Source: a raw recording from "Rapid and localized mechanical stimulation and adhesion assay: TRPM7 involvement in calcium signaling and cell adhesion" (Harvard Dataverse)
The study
The authors vibrate a soft gel beside cultured human umbilical vein endothelial cells (HUVECs) with a glass probe and record intracellular calcium. One series varies the gel coating; the other compares siRNA against the ion channel TRPM7 with non-targeting siRNA.

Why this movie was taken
It is one of many single-field recordings in the TRPM7 siRNA group, collected to compare calcium before and after vibration between treatments; it was not chosen as an example. Cells sit on fibronectin-coated polyacrylamide (about 20 kPa) at 37 C, with siRNA given 2 days earlier. Left: DIC. Right: same field, YPet/ECFP ratio of the Cameleon calcium sensor (higher = more calcium; log scale, blue <=1.5, cyan 2.0, green 2.7, yellow 3.7, red >=5). Brightness follows sensor fluorescence; colour in dim areas is unreliable. Widefield, 40x, about 0.4 µm per pixel (inferred). The 16 frames are uneven: 0-120 s every 30 s, then 238, 243, 253-303 s every 10 s, and 333, 363, 393 s. The stimulus falls in the unfilmed gap between frames 5 and 6 (120-238 s); its exact time and the probe position are not recorded. Fluorescence is smoothed and background-subtracted, without bleach or drift correction.

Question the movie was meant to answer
Does the calcium ratio in a TRPM7 siRNA-treated cell differ before and after local gel vibration, and if so, where and for how long?

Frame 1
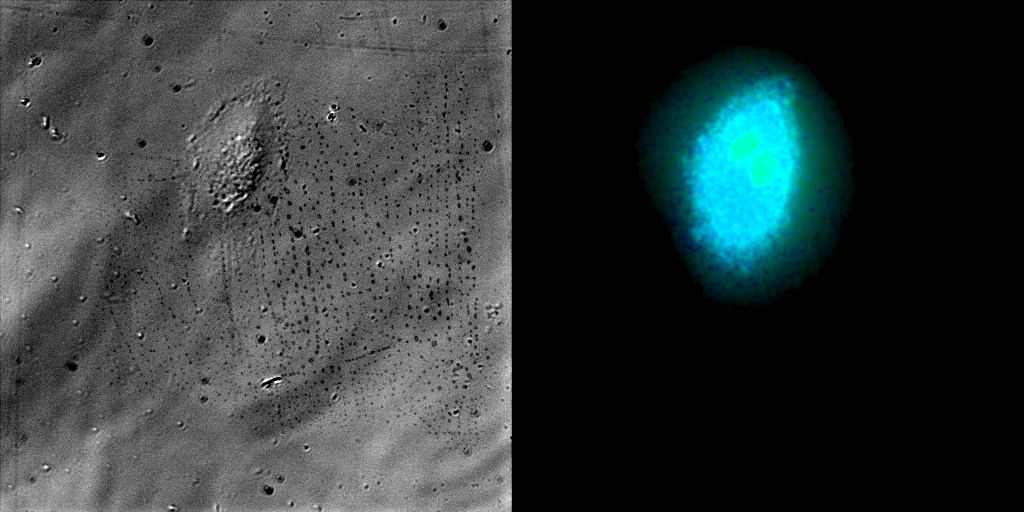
This is a single human umbilical vein endothelial cell, the type that lines vessels and senses mechanical force, attached through integrins to fibronectin on a soft gel. Its Cameleon sensor reports free calcium: binding brings ECFP and YPet closer together, raising the ratio. Endothelial cells normally keep cytosolic calcium low with pumps in the plasma membrane and ER; stretch can raise it through entry channels or release from stores. TRPM7, a calcium- and magnesium-permeable channel with a kinase domain, is a candidate force-sensitive entry route. siRNA should have lowered its level here, though this movie cannot show by how much. The gel vibration will test whether the cell still responds.

Before the stimulus, the cell appears to be at rest, with a nearly uniform ratio just under 2 and no wave. Two adjacent oval patches, each about 11 µm across, read about 8% higher, one at the border of the granular, organelle-rich cell centre and one within it. Their size suits nuclei, and other cells in this series carry similar ovals, so this may be a binucleate cell; multinucleated cells occur in HUVEC cultures (PMC13362034). The dim surround is probably out-of-focus light. The cell is compact, tapering to a tip at one end and broad and thin at the other, which fits limited spreading. The dots around it come from the optics, so they give no migration direction. One frame cannot establish a stable baseline.

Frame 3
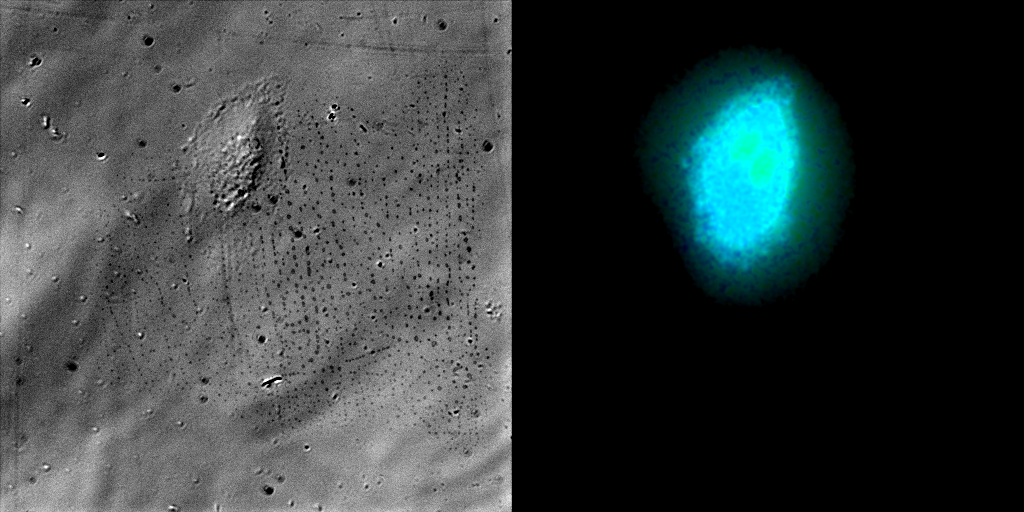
The cell is holding its resting calcium steady. Across three samples the ratio stays near 2 throughout the cell body, with no wave and no spreading rise, so calcium leak and pump removal appear balanced before any vibration. Samples this far apart (about 30 s by the recording schedule, which puts this one nearer 60 s than the label) could still miss a brief spike.

The two slightly higher central patches persist in the same places. Single local release events usually last seconds or less in other cells, so these are more likely a standing feature, such as sensor in or around the nucleus reading differently from the cytosol, though repeated release at fixed sites is not excluded. The cell keeps its compact outline and shows no clear retraction or migration; the granules at its centre look slightly rearranged, from organelle movement or a small focus change. The resting state says nothing yet about TRPM7's role under force.

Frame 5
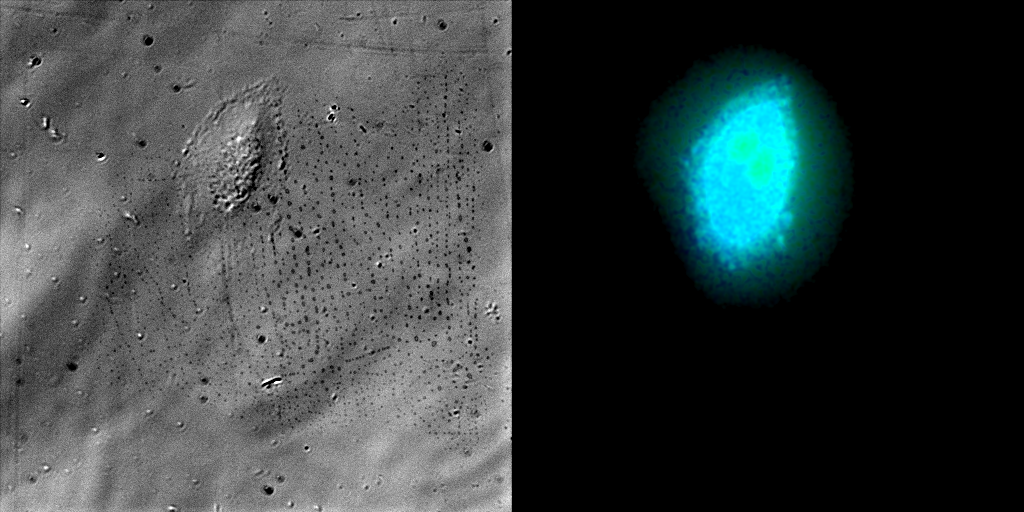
The cell reaches the end of its unstimulated period with calcium still at rest. The Cameleon ratio stays near 2 across the cell body, with no spreading rise, new hotspot or clear downward drift, so entry and leak still appear matched by pumping into the ER and out of the cell. By the recording schedule this is the fifth sample, near 120 s and the last before the vibration gap, so it completes the baseline for later comparison. Brief spikes between samples remain possible.

The two higher patches keep their positions and shapes without spreading, which further favours a fixed compartment or sensor difference over calcium release; they are probably nuclear, but no nuclear marker settles this. The cell's edge is active even unstimulated: at the broad end, opposite the tapered tip, a small sensor-filled projection has grown out over the last minute, with a faint ridge in the transmitted-light image. This is probably a local ruffle or protrusion, made without a visible calcium rise. The rest of the cell stays attached without clear retraction. Low, steady calcium does not show that TRPM7 is absent or idle at rest, since other transport could compensate.

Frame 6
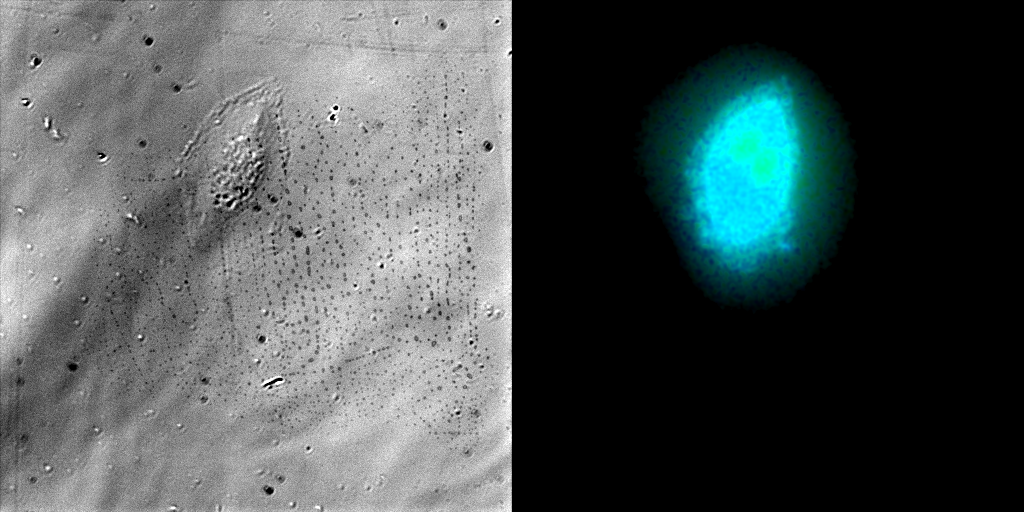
By the recording schedule this sixth sample falls at about 238 s, the first after the unfilmed vibration gap, and the cell's calcium is at its resting level. The mean Cameleon ratio is unchanged from before the gap to within 1%, with no wave or lasting local rise. The two central patches keep their shape and level, supporting a standing compartment or sensor difference.

In the published protocol the pause is for placing the probe, and imaging resumes immediately after vibration (PMC3203865). If that held here, most of the two-minute gap came before the stimulus, and a transient that rose and was fully cleared is unlikely. Untreated HUVECs in that work responded globally in 80% of cases and locally in the rest, so a silent cell is unusual. Reduced TRPM7 entry would fit, but so would weak force reaching this cell, and this recording alone cannot separate them.

The cell stays attached without gross contraction. The projection at its broad end, present before the gap, has lengthened by roughly 3 µm, and the outer margin there has moved out, so the edge is extending locally. Its smoother margin and altered central vesicles may partly reflect a focus shift across the gap.

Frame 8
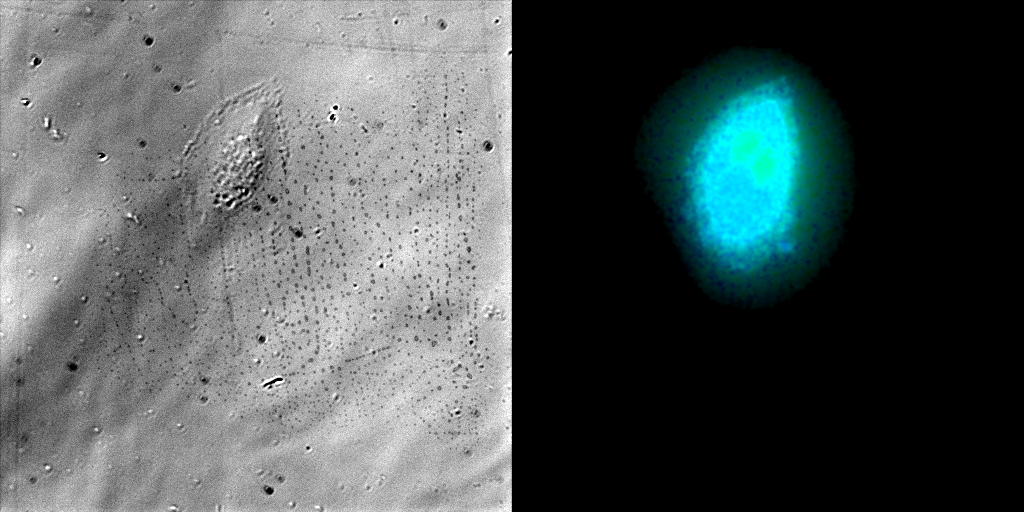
The cell is holding its calcium at resting level after the vibration gap, with no delayed response. By the schedule these samples fall at about 238, 243 and 253 s, so only about 15 s passes. The Cameleon ratio stays near 2 throughout, with no wave from the margin, no new hotspot and no clear fall. A transient still being cleared by pumps should show as a declining ratio: non-targeting control cells in this series start near or above 5 in their first image after the gap and take tens of seconds to fall back. This cell shows no such tail, so it probably responded little or not at all. Reduced TRPM7 entry or weak local force remain possible causes; a missed transient is less likely.

The two central patches hold their place and level, again suggesting a standing compartment or sensor difference. The small projection at the broad end keeps its place, and its signal is too dim to report local calcium reliably. The cell stays spread, without visible contraction.

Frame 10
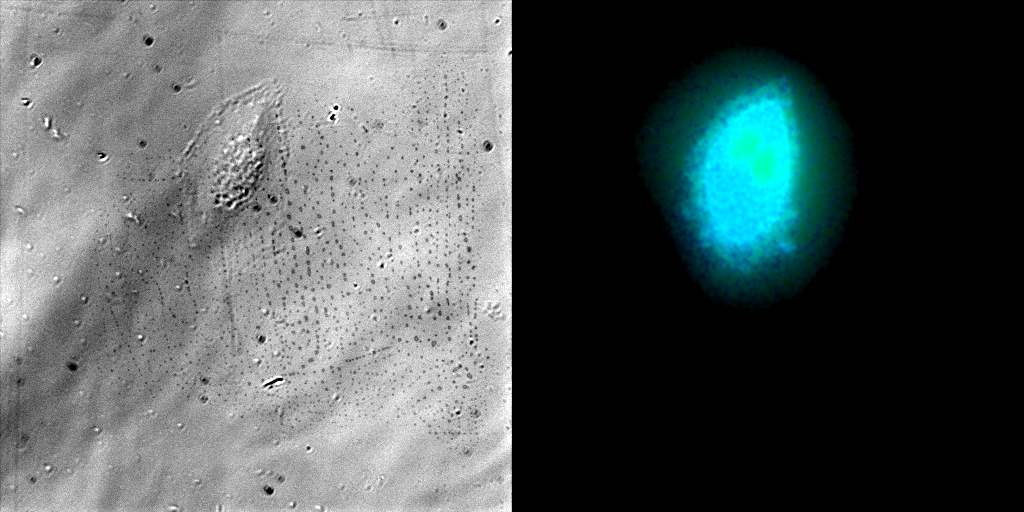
The cell still shows no calcium response after the vibration gap. By the schedule these samples fall at about 253, 263 and 273 s, so the observed post-gap period now reaches about 35 s. The Cameleon ratio stays near 2, with no wave, local burst or repeated spike. The cell body reads marginally higher at the end, but the shift, about 0.2%, is within the sample-to-sample scatter.

Ten-second sampling would probably catch a sustained rise, such as one kept up by store-operated entry after ER release, so that kind of late response looks unlikely here. It could not exclude brief flickers. The lack of response fits reduced TRPM7 entry, but equally weak force at this cell.

The two central patches stay in place without spreading. On the flank near the broad end, a tiny sensor-containing bump begins to stand out at the edge, with matching relief in transmitted light; it is probably a new bleb or ruffle rather than a calcium event, since its ratio does not rise. The outer margin otherwise holds, so there is no visible contraction that would suggest a calcium-driven actomyosin response.

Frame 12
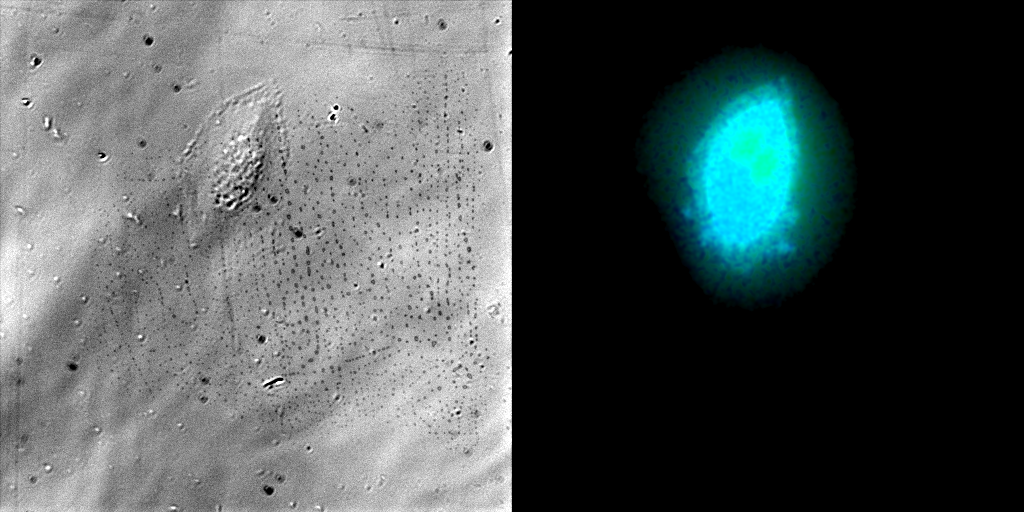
The cell is still keeping its calcium near rest, with no late response. By the schedule these samples fall at about 273, 283 and 293 s, extending the post-gap record to about 55 s. The Cameleon ratio stays near 2 throughout the cell body, without a wave, spike or marginal hotspot. The average has edged up by less than 0.5% over these samples, too little to call calcium entry.

Slow oscillations, which in other cells can repeat over tens of seconds to minutes through cycles of ER release and refilling, have not appeared, although a longer period cannot be excluded. The two central patches keep their places and levels, which gives no sign of new release there.

The clearest change is at the edge: the small bump on the flank near the broad end becomes brighter in sensor and more raised in transmitted light, while its ratio stays at the level of the surrounding rim. A bleb or small ruffle filling with cytoplasm would do this without a calcium rise. The rest of the margin and the granular centre hold their form, so the cell stays attached without visible contraction. This prolonged quiet still cannot distinguish TRPM7 loss from weak local force.

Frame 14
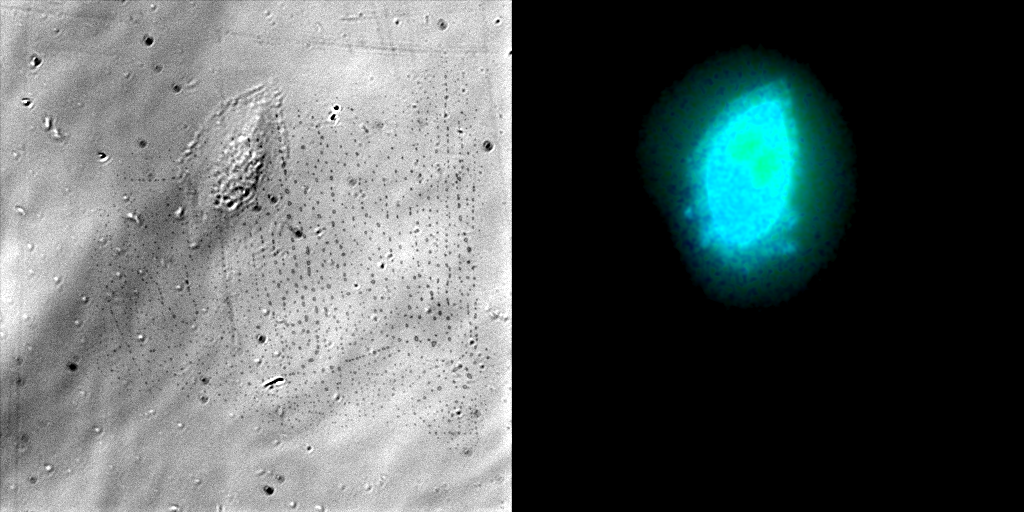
The cell remains close to resting calcium, now about 95 s after the first post-gap sample. By the schedule these samples fall at about 293, 303 and 333 s. The Cameleon ratio stays near 2 across the cell body, with no wave; its average is about 0.5% higher in the last sample, in the patches as well as the cytosol. Pumps and leak therefore still appear nearly balanced, and a large, sustained calcium entry after vibration is unlikely. With sampling back to 30 s in the last step, a short spike could be missed again.

The central patches persist, as expected for a standing sensor or compartment difference. The projection at the broad end persists, and the bump on the adjoining flank is now a distinct sensor-filled spot that also stands up in transmitted light. Both fit small protrusions or blebs, since the outer margin around them is not drawing back; both are too dim to indicate local calcium. The bright, thicker part of the cell is slightly narrower than before the gap, which makes these edge structures look more separate. The central vesicles look a little altered, probably through organelle movement and some focus change. Attachment is maintained without clear contraction.

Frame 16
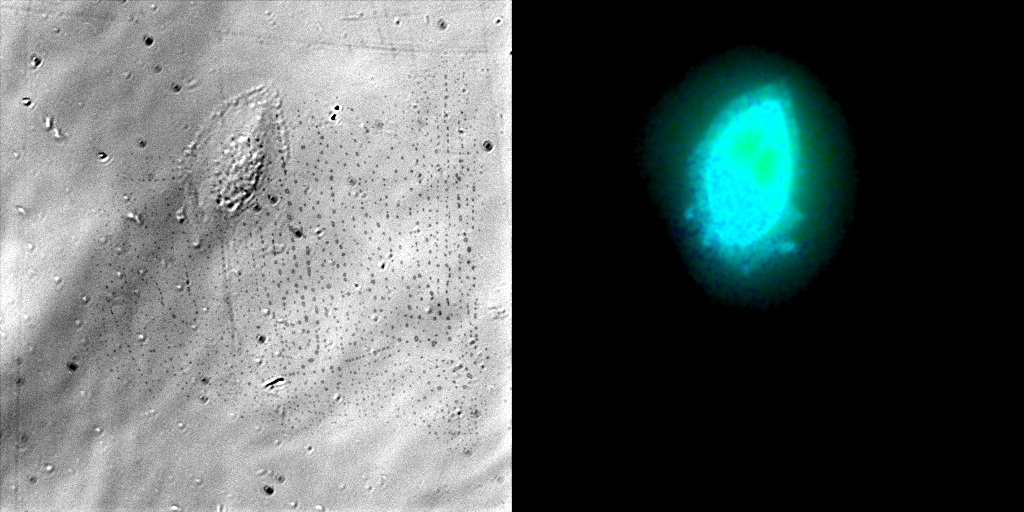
The cell ends the recording near resting calcium, about 155 s after the first post-gap sample. By the schedule, these last samples fall at about 333, 363 and 393 s. The Cameleon ratio climbs by about 1.7% over this minute, steadily and almost evenly across cytosol, central patches and rim, with no marginal source. That is above the earlier scatter, so the change is probably real, but its cause is open. Bleaching fits poorly, because the closely spaced exposures earlier changed the ratio far less. A small shift in the pump-leak balance could do it, as could pH, temperature or optical drift. It stays well below the 10% used for calling a response in related work (PMC3203865). The two central patches stay fixed.

The projection and the flank bump persist at the broad end. The thick body is slightly narrower than early on, while the outer edge there has not withdrawn, so small protrusions or blebs fit better than membrane left behind by retraction. The cell also shows no migration: it shifts together with the gel.

For this cell, no clear calcium response appears after vibration. Other cells in this series make a blanket effect of the siRNA unlikely: two non-targeting controls rose steeply and globally, yet another TRPM7 siRNA cell from the same dish also rose, locally at first and then more slowly across the cell. Attributing this cell's quiet to TRPM7 loss would need many cells and a measure of knockdown and force.

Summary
Endothelial cells keep cytosolic calcium low by balancing leak against pumping into the ER and out of the cell. Force can disturb that balance through channel entry or store release, with TRPM7 a candidate route. This HUVEC, given TRPM7 siRNA, held a resting Cameleon ratio near 2 from 0 to 120 s. At 238 s, after the unfilmed vibration gap, it was unchanged, and it stayed within 1% of baseline through the 10-second sampling to 303 s, without a wave, sustained rise or decaying tail. The ratio then climbed evenly across the cell by about 2% to 393 s. Two nucleus-sized central patches read higher throughout.

The cell stayed attached without gross contraction or migration. At its broad end a small projection grew from about 60 s, before the stimulus, and was longer after the gap; a second bump arose on the adjoining flank between about 253 and 303 s. The thick body narrowed slightly while the outer edge there held or extended. (Times follow the recording schedule.)

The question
The movie answers largely in the negative for this cell: I see no calcium response to vibration, either across the cell or at a local site. Frames 1-5 (0-120 s) give the baseline; frames 6-13 (238-303 s) show no response. The rise over frames 14-16 (333-393 s) is uniform, late and far below the 10% used to call a response in related work (PMC3203865).

The gap of 120-238 s was not filmed, but in the published protocol imaging resumes immediately after vibration (PMC3203865). If so, a hidden transient is unlikely: two non-targeting controls from this series started near or above a ratio of 5 in the first image after the gap and took roughly 20-60 s to settle close to baseline. Another TRPM7 siRNA cell from the same dish did respond, with a local rise that spread and lasted minutes, so the treatment does not abolish responses in every cell. Without force, knockdown or more cells, this cell's quiet cannot be assigned to TRPM7 loss.

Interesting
The two central patches, each about 11 µm across, read about 8% higher before and after the gap. Similar ovals appear in other cells of the series, so they are probably nuclei, perhaps of a binucleate cell. The higher ratio need not mean more calcium: nuclear and cytosolic calcium were similar at rest in HeLa cells (PMC8467696), so sensor environment may differ. A nuclear dye and in-cell calibration with ionomycin and a calcium chelator would test this.

The edge forms a projection and a bump without a detected calcium rise. Ruffles or blebs are the likeliest reading. The first began before vibration, so it is not a response to it; the second came after, but its link is unproven. Membrane and actin labels, focus lock and unvibrated cells would help.

The slow final rise exceeds the earlier scatter and does not track the number of exposures, so bleaching is a poor explanation. It could be a small whole-cell calcium change or a pH, temperature or optical drift. Longer filming, a calcium-insensitive sensor and unvibrated cells would separate these.

